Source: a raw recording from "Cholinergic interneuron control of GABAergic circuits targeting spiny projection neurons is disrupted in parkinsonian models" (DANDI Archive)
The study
Cholinergic interneurons release acetylcholine, which acts on GABAergic interneurons that regulate spiny projection neurons. The authors ask how this circuit works in healthy mice and in Parkinson's disease models.

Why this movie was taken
It is one of many repeated trials made to compare electrically evoked acetylcholine release between control and model mice. This is a control male C57BL/6 mouse (mouse 2, slice 2, field 1, trial 3); any drug is not specified here. A 280 µm sagittal live slice of striatum was imaged by two-photon microscopy at 920 nm. GRAB-ACh3.0 is a membrane sensor that brightens when it binds extracellular acetylcholine. Left: fluorescence, fixed contrast. Right: dF/F against the 3 s before the pulse, black -20% to white +150%. The field is a disc 50 µm across; black corners and central dot are unscanned. There are 142 frames, about 51 ms apart, from 0 to 7.244 s. One electrical pulse is logged at 4.95 s, from a bipolar electrode outside the field. Three-frame smoothing blurs timing slightly; both panels are spatially smoothed. Fine flicker is photon noise; motion and bleaching are uncorrected. Only about 2.3 s follow the pulse. Bright structures are not identified.

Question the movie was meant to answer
Does the acetylcholine sensor signal change around a single electrical pulse in control striatum and, if so, when, where and for how long?

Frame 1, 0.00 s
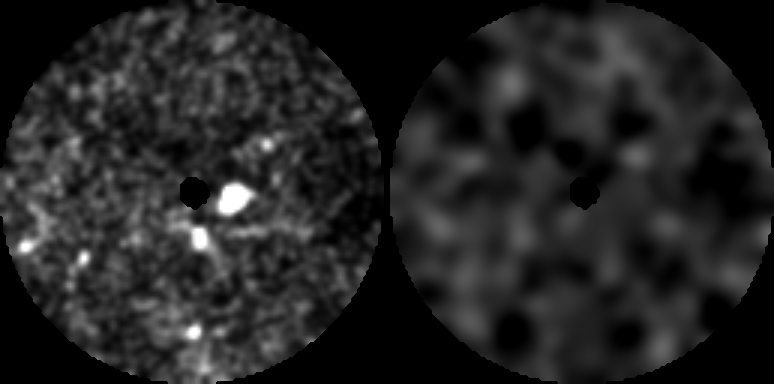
The striatal neuropil is at rest here, almost five seconds before the pulse. Cholinergic interneurons make up only a percent or two of striatal neurons, but their axons branch so densely that a 50 µm field should hold many release sites. From other work, many of these cells fire spontaneously even in slices. The acetylcholine they release excites GABAergic interneurons through nicotinic receptors, acts on spiny projection neurons through muscarinic receptors, and restrains its own release through muscarinic autoreceptors. Acetylcholinesterase breaks it down quickly, so each release should be brief.

GRAB-ACh3.0, built on a muscarinic M3 receptor, reports acetylcholine outside the membranes that carry it. The pulse will probably depolarise cholinergic axons directly, along with other fibres, testing how much transmitter they release and how fast it is cleared.

At present the sensor gives a dim, grainy signal across the neuropil, with a few intense spots and a thin process, probably a sensor-bearing neurite. The spots' steady brightness need not mean local acetylcholine; dense sensor expression or autofluorescence could explain it. The dF/F map hovers around baseline in weak patches that photon noise can explain, so there is no evident release event. Tonic acetylcholine may be present, but it would be absorbed into the baseline.

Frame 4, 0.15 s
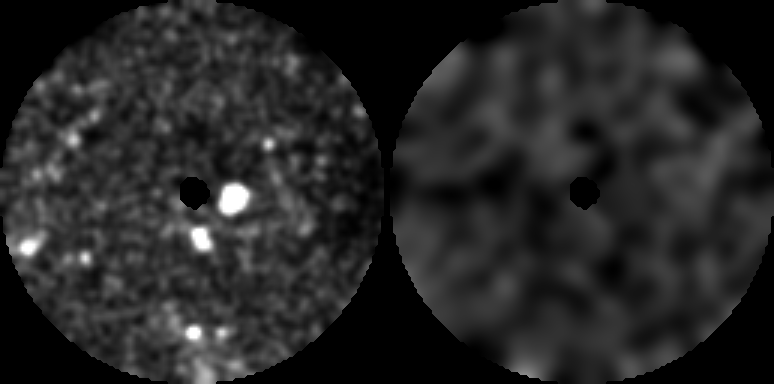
The striatal neuropil remains at rest, and the sensor reports no acetylcholine release over these 150 ms. In other work, GRAB-ACh3.0 lets go of acetylcholine over hundreds of milliseconds, so even a brief release should leave a patch that brightens and then fades in place over several frames. Here the weak dF/F patches shift and re-form from frame to frame, as photon noise would. Spontaneous firing of cholinergic interneurons could still be releasing small, scattered amounts below this noise.

The intense spots hold their places and brightness with no matching rise in dF/F, which fits a fixed source such as dense sensor or autofluorescence better than fluctuating release. The thin process beside them is fainter now, probably from noise or a slight focus shift; its identity as a neurite is less secure than I suggested.

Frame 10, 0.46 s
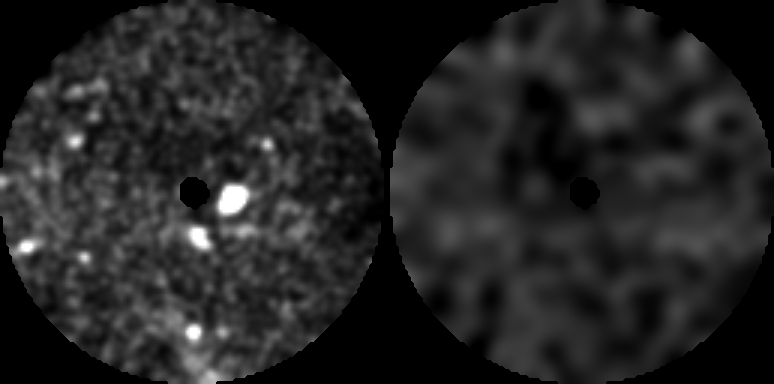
The striatal neuropil is still at rest, and the sensor shows no convincing acetylcholine release. The best candidate is a small patch beside the unscanned centre, which brightens weakly in dF/F at about 0.21 s, peaks near 0.26 s and is gone by 0.36 s. A spontaneously firing cholinergic axon could in principle produce such a local rise. However, the patch is barely stronger than its neighbours, lasts about as long as the three-frame smoothing window, and lies in dim neuropil, where few photons exaggerate fractional changes. Noise is the simpler explanation. This tightens my earlier test: a release patch should outlast three frames, since smoothing alone can carry noise that far.

No rise spreads across the field either, so any synchronous firing of the local cholinergic axons is releasing too little to detect. Steady tonic acetylcholine would remain hidden in the baseline.

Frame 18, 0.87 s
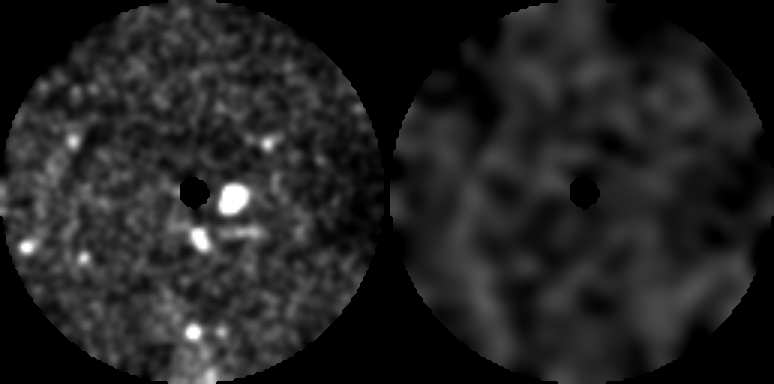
The striatal neuropil stays at rest, and the sensor still shows no convincing acetylcholine release. The strongest candidate is a patch in the dim neuropil near the field's edge, on the same side as the brightest spot. It is raised from about 0.62 to 0.72 s and lost by 0.82 s, borderline for my three-frame test. A neighbouring dip in dF/F lasts about as long, and random fluctuation predicts such paired rises and falls. A small spontaneous release cannot be excluded, but noise explains both. The broader bands that replace it at 0.87 s are equally weak and have no lasting precursor.

The thin process beside the bright spots keeps reappearing in the same place and is clear again now. That makes it a real, fixed structure, so I was too doubtful earlier; a sensor-bearing neurite remains plausible. Its changing visibility without a distinct dF/F rise along it suggests noise or slight focus shifts rather than acetylcholine binding.

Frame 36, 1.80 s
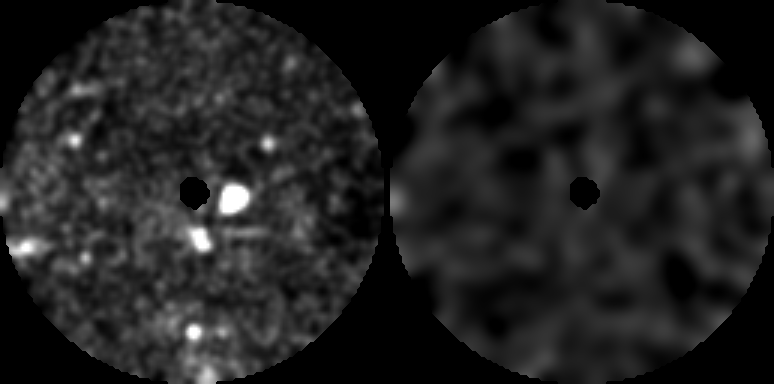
The striatal neuropil remains at rest, although one candidate for spontaneous release deserves a closer look. In the dim neuropil beyond the brightest spot, a dF/F patch rises from 1.34 s and peaks near 1.49 s; as it fades, a second peaks about 3 µm away at 1.64 s and is gone by 1.80 s. A cholinergic axon firing unprompted could do this, with the sensor lingering after the transmitter is broken down. However, each site stays bright only a little longer than the smoothing window, and a similar patch close by at 1.03 s was gone by 1.18 s, so low-photon noise remains the likelier source.

The brightest spot, which yields far more photons, stays smooth and near zero in dF/F, supporting that reading. The baseline is taken from about 1.95 s onward, so these earlier frames are being compared with later ones. On that scale the neuropil has been fading slowly: its mean dF/F slips from about 8% at 0.2 s to 1% by 1.80 s. Comparable control trials fade by a similar amount over the same period, so bleaching under the laser is the likely cause, although a falling acetylcholine tone would look the same.

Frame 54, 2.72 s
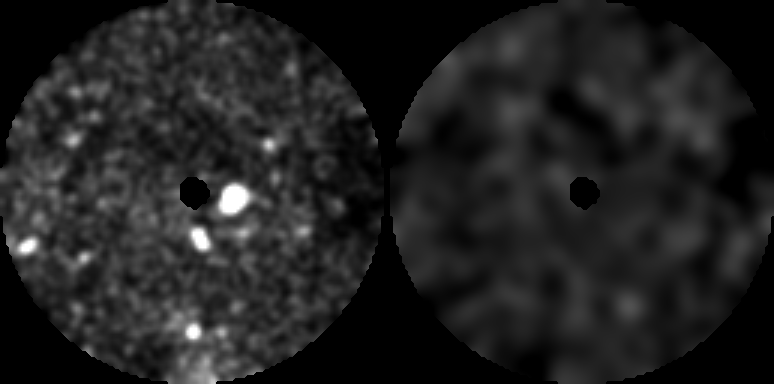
The striatal neuropil stays at rest, with no acetylcholine release that the sensor can resolve. The strongest dF/F patches lie in dim neuropil at the field's edge, at about 1.95 s and, on the opposite side, at 2.67 s. Each rises over 50 to 100 ms and is lost almost as fast, without the slower fading tail that bound acetylcholine should leave, so photon noise explains them better.

A weaker patch beyond the brightest spot at 2.11 to 2.16 s falls on the same site as the 1.64 s candidate, about half a second later. That is what a regularly firing axon might produce, so a repeat cannot be dismissed. However, it is no stronger than fluctuations elsewhere, is gone by 2.21 s, and does not come back in the half second that follows.

From 1.95 s these frames also belong to the baseline, so values near zero on average are partly built in and cannot rule out tonic acetylcholine. They do show how much the resting signal fluctuates: an evoked response must exceed this flicker, and probably span many release sites, to be convincing.

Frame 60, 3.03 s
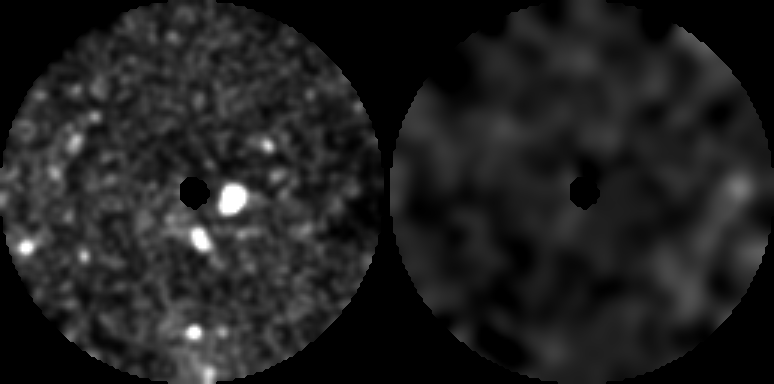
The striatal neuropil is still at rest, with no established acetylcholine release, though one new candidate appears at the end. In the dim neuropil near the field's edge, beyond the brightest spot, a dF/F patch emerges at 2.98 s and by 3.03 s extends into a streak. A stretch of cholinergic axon releasing from several varicosities could give that shape. However, the fluorescence shows no matching process, and this region was among the darkest in dF/F moments earlier, so smoothed photon noise is likelier. If acetylcholine is bound there, the streak should stay in place and fade slowly after this.

A weaker patch beside a small bright spot holds its position from about 2.77 to 2.93 s, slightly longer than smoothing alone explains. It neither rises sharply nor decays clearly, as the sensor should after a release, so persistence alone is not convincing evidence. The bright spots and the thin process stay put, so the tissue has not moved appreciably.

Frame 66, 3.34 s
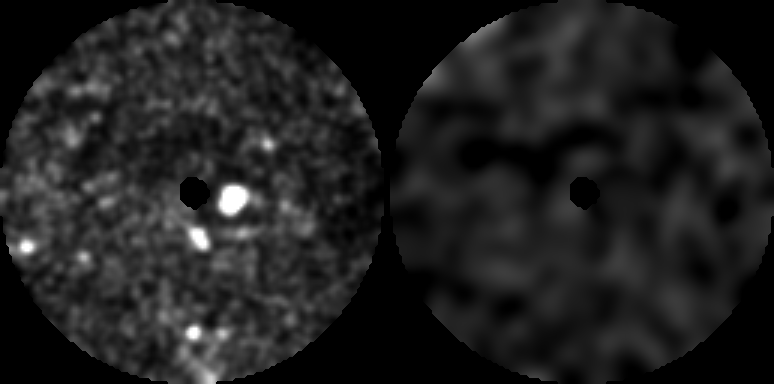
The striatal neuropil remains at rest, and the streak I flagged at 3.03 s only partly passes its test as a release event. By 3.08 s it has broken into a loose ring, which a line of varicosities should not do. Its brighter end, however, stays in place and declines unevenly through 3.19 s, reaching baseline only by about 3.29 s. A spontaneous release from one cholinergic varicosity could leave such a tail. It lies in dim neuropil where dF/F fluctuates strongly, so noise is still at least as likely, and one event cannot decide between them.

A second candidate beside the unscanned centre rises at 3.08 s and stays raised to 3.19 s, but its peak moves by 2 to 3 µm over that time. It lasts only about as long as the smoothing window and leaves no fixed, decaying tail. Without a shared rise across the field, there is still no sign of synchronous cholinergic firing.

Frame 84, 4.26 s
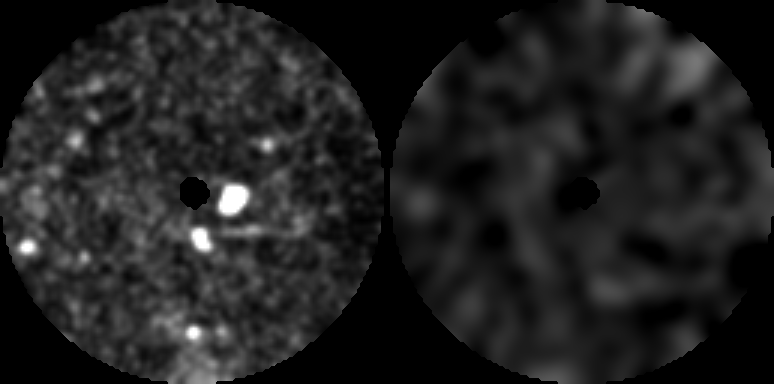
The striatal neuropil is still at rest, about 0.7 s before the pulse, and the sensor shows no convincing acetylcholine release. In the dim neuropil beyond the brightest spot, dF/F is raised near the field's edge at about 3.80, 3.96 and 4.11 s, and at 4.11 s a faint fluorescent spot coincides with it. Repeated release from one cholinergic varicosity could look like this. However, the raised area shifts by several micrometres and is almost gone by 4.26 s, and this photon-poor region has produced similar patches before, so noise remains likelier.

The strongest patches at 4.26 s, near another stretch of the edge, have no matching precursor at 4.11 s. If bound acetylcholine causes them, they should fade in place.

The thin process is clear again without a matching dF/F rise along it, which supports a fixed structure whose visibility varies through noise or focus. Nothing suggests the cholinergic axons are firing together before stimulation.

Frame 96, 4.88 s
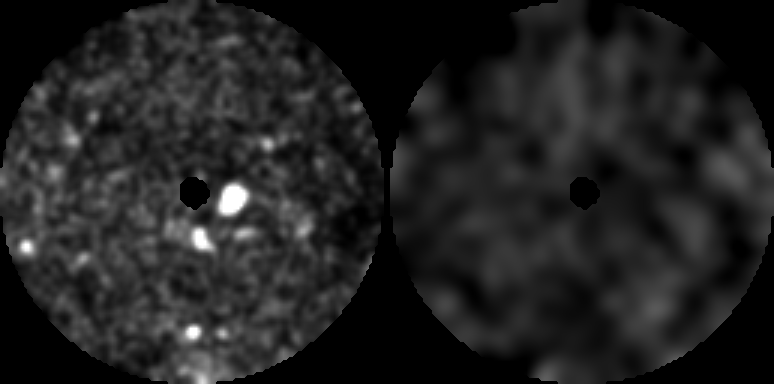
The striatal neuropil is still at rest about 70 ms before the pulse, and the sensor shows no convincing acetylcholine release. The patches flagged at 4.26 s fail their test: by 4.37 s only a sliver remains at the field's edge, and by 4.47 s the main site is back at background. Bound acetylcholine should have left a slower fading tail in place, so noise is the likelier cause. The weak bands and patches at 4.88 s have no steady precursor and stay within the earlier flicker.

At 4.57 s a faint oblique line meets a small bright spot near the edge, then is lost by 4.68 s. It could be a neurite briefly in focus, but one appearance cannot establish that.

The bright spots hold position and brightness, so the tissue is stable. If the pulse recruits many cholinergic axons together, the sensor should rise across much of the neuropil at once, unlike anything so far.

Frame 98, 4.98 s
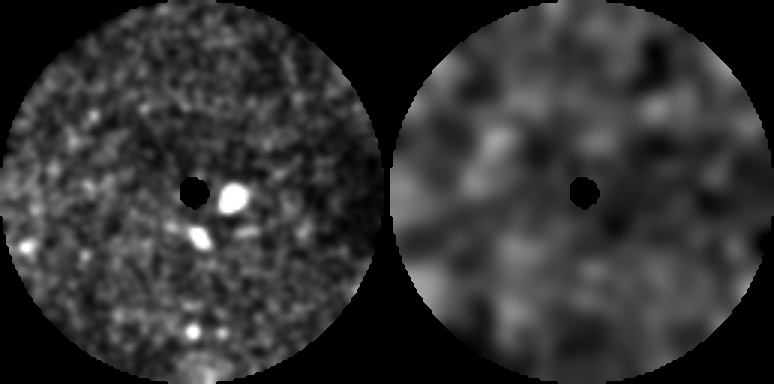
The striatal cholinergic axons have probably just released acetylcholine together in response to the pulse. For the first time the sensor brightens across much of the neuropil at once: mean dF/F, within a few percent of zero until now, is about 13% at 4.93 s and 25% at 4.98 s. The 4.93 s rise precedes the logged pulse, but three-frame smoothing pulls the response forward, and that frame's own scan probably runs past the pulse, so it need not be spontaneous release.

The pulse probably triggers axonal spikes, calcium entry at varicosities and vesicle fusion within milliseconds; the sensor's binding and the smoothing would stretch this into the rise seen here.

The increase is patchy and stronger on the side of the field away from the brightest spot. Uneven axon recruitment, release-site density or noise could explain this. The brightest spot stays near zero, which fits autofluorescence or unresponsive sensor, but its fixed light would also shrink a neuropil-sized gain there to a few percent. The dimmest neuropil gains only about half as much light as brighter neuropil, as responding sensor should, which argues against a uniform added-light artefact. A sustained rise over the next frames would confirm release.

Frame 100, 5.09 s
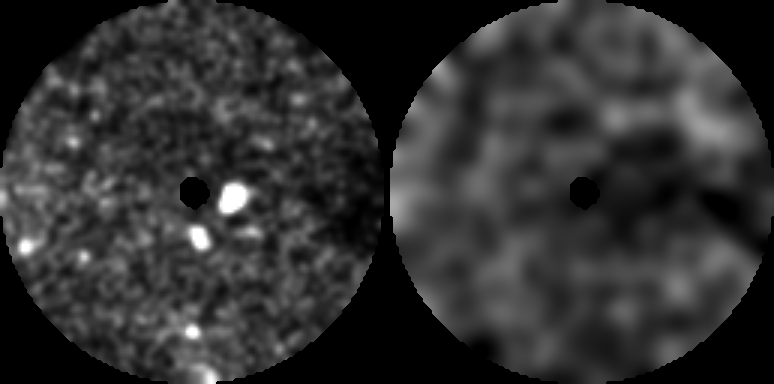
The acetylcholine signal has already passed its maximum: mean dF/F across the neuropil is highest at 5.03 s, at about 27%, and has slipped to about 23% by 5.09 s, some 140 ms after the pulse. The rise has nevertheless lasted several frames, which passes the test I set and makes evoked release the best explanation. The smoothing window at 5.09 s holds only post-pulse frames, so the signal is no longer a smeared stimulus-time event. A peak within about 100 ms fits one synchronous burst of release that probably ended much earlier. Acetylcholinesterase should be clearing the transmitter while slow unbinding keeps the sensor bright.

The neuropil around and beyond the brightest spot has sunk back to near or below baseline. Low photon counts alone do not explain this, because equally dim neuropil elsewhere in the field responds strongly. It may be a cell body or fibre bundle with little responsive sensor, or local movement may mask a response. Next to it, an arc strengthens from 5.03 to 5.09 s while the field as a whole declines, so the response is less one-sided than I described at 4.98 s. Its shifting shape prevents me from assigning it to particular varicosities.

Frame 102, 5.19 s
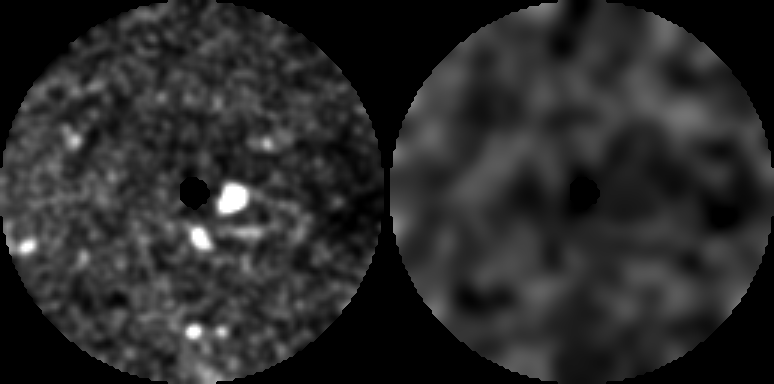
The acetylcholine signal keeps falling across the neuropil: mean dF/F drops to about 17% at 5.14 s and 13% at 5.19 s, roughly half its maximum some 240 ms after the pulse, though much of the field is still modestly above baseline. With no second pulse, acetylcholinesterase is probably removing the transmitter faster than any remaining release replaces it. In other work on striatal slices, a compound that inhibits this enzyme prolongs the GRAB-ACh3.0 signal without changing the peak after a single pulse (PMC13449880). The sensor's own unbinding would add to the visible tail, so free acetylcholine may have dropped sooner than this.

The arc beyond the brightest spot weakens over these frames and leaves one dimmer patch near its strongest part by 5.19 s. That roughly fits the fade-in-place expected of bound acetylcholine better than the earlier candidates did, but noise still reshapes it. The larger bright spots hold position and brightness, so a large focus shift is an unlikely cause of the decline.

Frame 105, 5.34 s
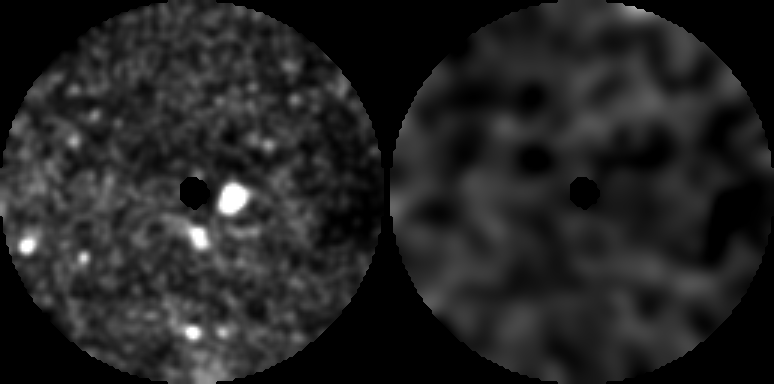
The striatal neuropil has lost most of its evoked acetylcholine signal by 5.34 s, about 390 ms after the pulse. dF/F falls across the field through 5.24 and 5.29 s, and near-baseline areas and dips now separate weak remnants. This fits one synchronous release with little sustained release afterward. Acetylcholinesterase has probably removed most of the free transmitter already, so the remaining decline may mainly reflect the sensor letting go.

The arc's last patch weakens and shifts by 5.29 s, and a patch beyond the thin process lasts to about 5.29 s before spreading into a faint band. Neither can be assigned to a particular varicosity. A new patch at the field's edge persists from 5.29 to 5.34 s, too briefly to establish late release.

The thin process fades while a faint line appears beside the neighbouring bright spot. A slight focus shift could therefore contribute locally, but the earlier, field-wide fall still favours clearance.

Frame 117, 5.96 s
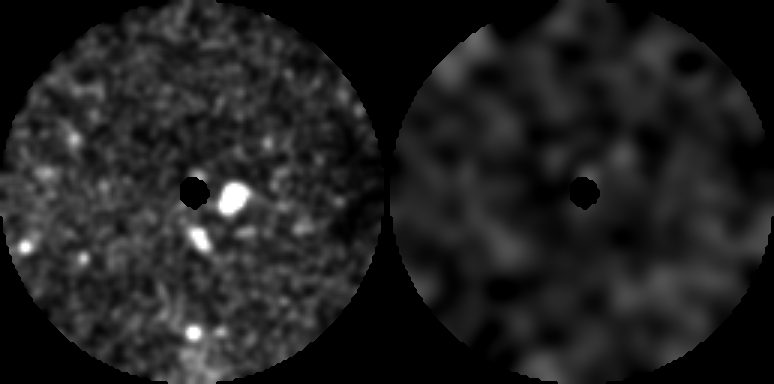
The striatal neuropil is nearly recovered from its evoked acetylcholine release. By 5.45 s, about 0.5 s after the pulse, the broad dF/F rise has given way to weak, shifting patches, and no single site stands out from the pre-pulse flicker. Averaged over the neuropil, however, a small tail of about 2 to 3% persists until roughly 5.8 s and is back at baseline by 5.86 s. The last acetylcholine leaving the sensor, or a little transmitter lingering or still being released, could account for it. There is no second field-wide rise, so any further cholinergic firing is too weak or scattered to resolve. Muscarinic autoreceptors could be restraining release, but this trial cannot test that.

The edge patch from 5.34 s is gone by 5.45 s, which argues against late local release. Patches beside the unscanned centre at 5.65 and 5.96 s do not persist in place between those times.

The thin process stays traceable in place through about 5.8 s and only weakens towards 5.96 s, and the bright spots keep their positions. The tissue has therefore not moved much, which makes the slow tail easier to accept as sensor signal.

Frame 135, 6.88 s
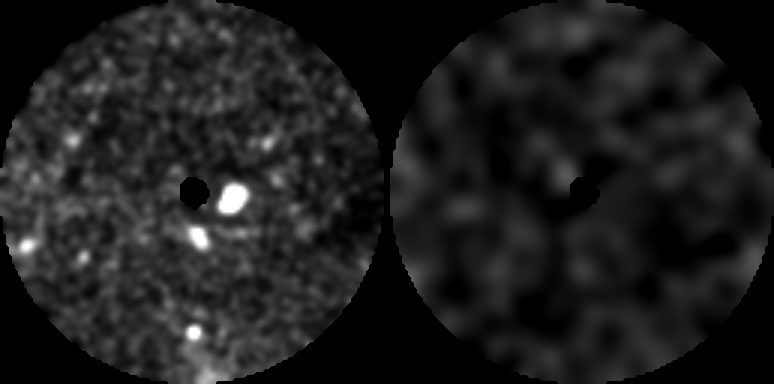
The striatal neuropil remains recovered almost 2 s after the pulse, and the sensor shows neither a second field-wide release nor a clear fall below baseline. The mean does drift to about 3% below baseline by 6.88 s, but comparable control trials drift similarly, so bleaching is the likelier cause. In other work, a synchronous cholinergic burst can be followed by a firing pause, partly through recurrent GABAergic inhibition. A brief loss of tonic acetylcholine would be hard to see here: dF/F dips beyond the brightest spot at 6.11 and 6.27 s are local, lie in dim neuropil and largely fill in by 6.42 s, so they are probably noise.

A patch beside the unscanned centre at 6.27 s is lost by 6.58 s, and another appears nearby at 6.88 s. Spontaneous release is possible, but neither shows a clear rise and decay.

The thin process is faint at first, is clearest at 6.42 s and stays faintly traceable. Its unchanged position makes tissue drift a weaker explanation for the evoked signal's decline.

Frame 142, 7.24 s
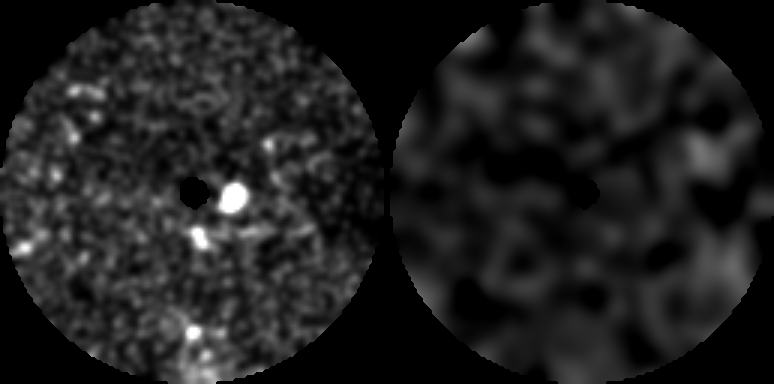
The striatal neuropil ends the trial recovered, with no second field-wide acetylcholine release about 2.3 s after the pulse. One late candidate lies beyond the brightest spot: a dF/F streak at 7.09 s weakens, then re-forms as a patch that is strongest at 7.24 s. A spontaneously active cholinergic varicosity could do this, but the patch changes shape in photon-poor neuropil, the last frame has no later frame to smooth it, and its decay is unrecorded.

Two small spots dim while a short row of puncta emerges and the thin process can be traced farther. A slight focus shift probably contributes, so these local changes need not report acetylcholine.

Overall, this trial supports one evoked release: the sensor rises at the pulse, peaks near 5.03 s at about 27% dF/F, halves within about 150 ms and keeps a tail of a few percent until roughly 5.8 s. The response is broad but patchy; free acetylcholine probably cleared sooner than the sensor signal. One trial cannot locate release sites or separate axonal recruitment from clearance.

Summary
Cholinergic interneurons supply the striatal neuropil through densely branched axons. Acetylcholinesterase limits how long their transmitter lasts, and GRAB-ACh3.0 reports acetylcholine outside the cells.

From 0 to about 4.9 s the neuropil was at rest: weak dF/F patches came and went. One near 3.0 s faded roughly in place over about 0.25 s, but in noisy, dim neuropil, so no spontaneous release was established. The whole field dimmed by about 7% over the first 2 s, as comparable control trials do, probably through bleaching. Tonic acetylcholine would be hidden in the baseline.

Around the 4.95 s pulse, the sensor brightened across much of the field: mean dF/F was about 13% at 4.93 s (probably smoothing and scan timing) and 25% at 4.98 s. It was highest at 5.03 s, near 27%, already lower at 5.09 s, about half by 5.19 s and about 5% at 5.34 s. A tail of 2 to 3% lasted until about 5.8 s. Synchronous axonal release followed by enzymatic clearance probably explains this, with sensor unbinding prolonging the visible tail. No second field-wide rise followed by 7.24 s; a late drift of about 3% below baseline fits bleaching. Bright spots and a thin process largely kept their positions, despite small focus changes.

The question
Yes, the sensor signal changes, but the movie answers the question only partly. When: it rises around the pulse, clearly by 4.98 s, and is highest near 5.03 s, about 80 ms after the logged pulse. Where: much of the neuropil responds, patchily, while the brightest spot stays near zero and the neuropil around and beyond it responds briefly or hardly at all. How long: it halves within about 150 ms of the peak, no single site stands out by 5.45 s, and the field average reaches baseline by about 5.86 s, roughly 0.9 s after the pulse. Frames at 1.80 and 4.26 s show the resting flicker, and 7.24 s the recovered state. Smoothing blurs onset, noise hides release sites, and one trial without a blocker cannot prove the signal is acetylcholine.

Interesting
1. The brightest spot stays near zero in dF/F throughout the evoked response. It may be autofluorescent, such as lipofuscin, or contain sensor inside a cell, out of reach of acetylcholine. Its fixed light would also shrink a neuropil-sized gain to a few percent, so the lack of a large response is secure but a small one is not excluded; the cause is unknown. Emission spectra and saturating acetylcholine would help distinguish these.

2. Neuropil around and beyond that spot responds poorly: averaged over 4.98 to 5.14 s, the dark region beyond it rises only about 2 ± 5%, while equally dim neuropil elsewhere rises about 40%. Scarce photons therefore do not explain the difference. It could be a cell body or fibre bundle with little responsive sensor or few cholinergic axons, or local movement could mask a response. The difference is fairly secure in this trial; its cause is a guess. Trial averaging, bath acetylcholine and ChAT staining could test it.

3. The evoked signal decays with a time constant of about 0.2 s, as in three other control trials (0.2 to 0.3 s), without a visible rebound or clear undershoot. Release may be a single burst, perhaps restrained by autoreceptors, although a cholinergic pause could be too small to detect. Recovery is moderately secure; the mechanism is a guess. Averaged trials with a muscarinic antagonist would also block this M3-based sensor, so paired pulses, cell recordings and acetylcholinesterase inhibition would be better tests.

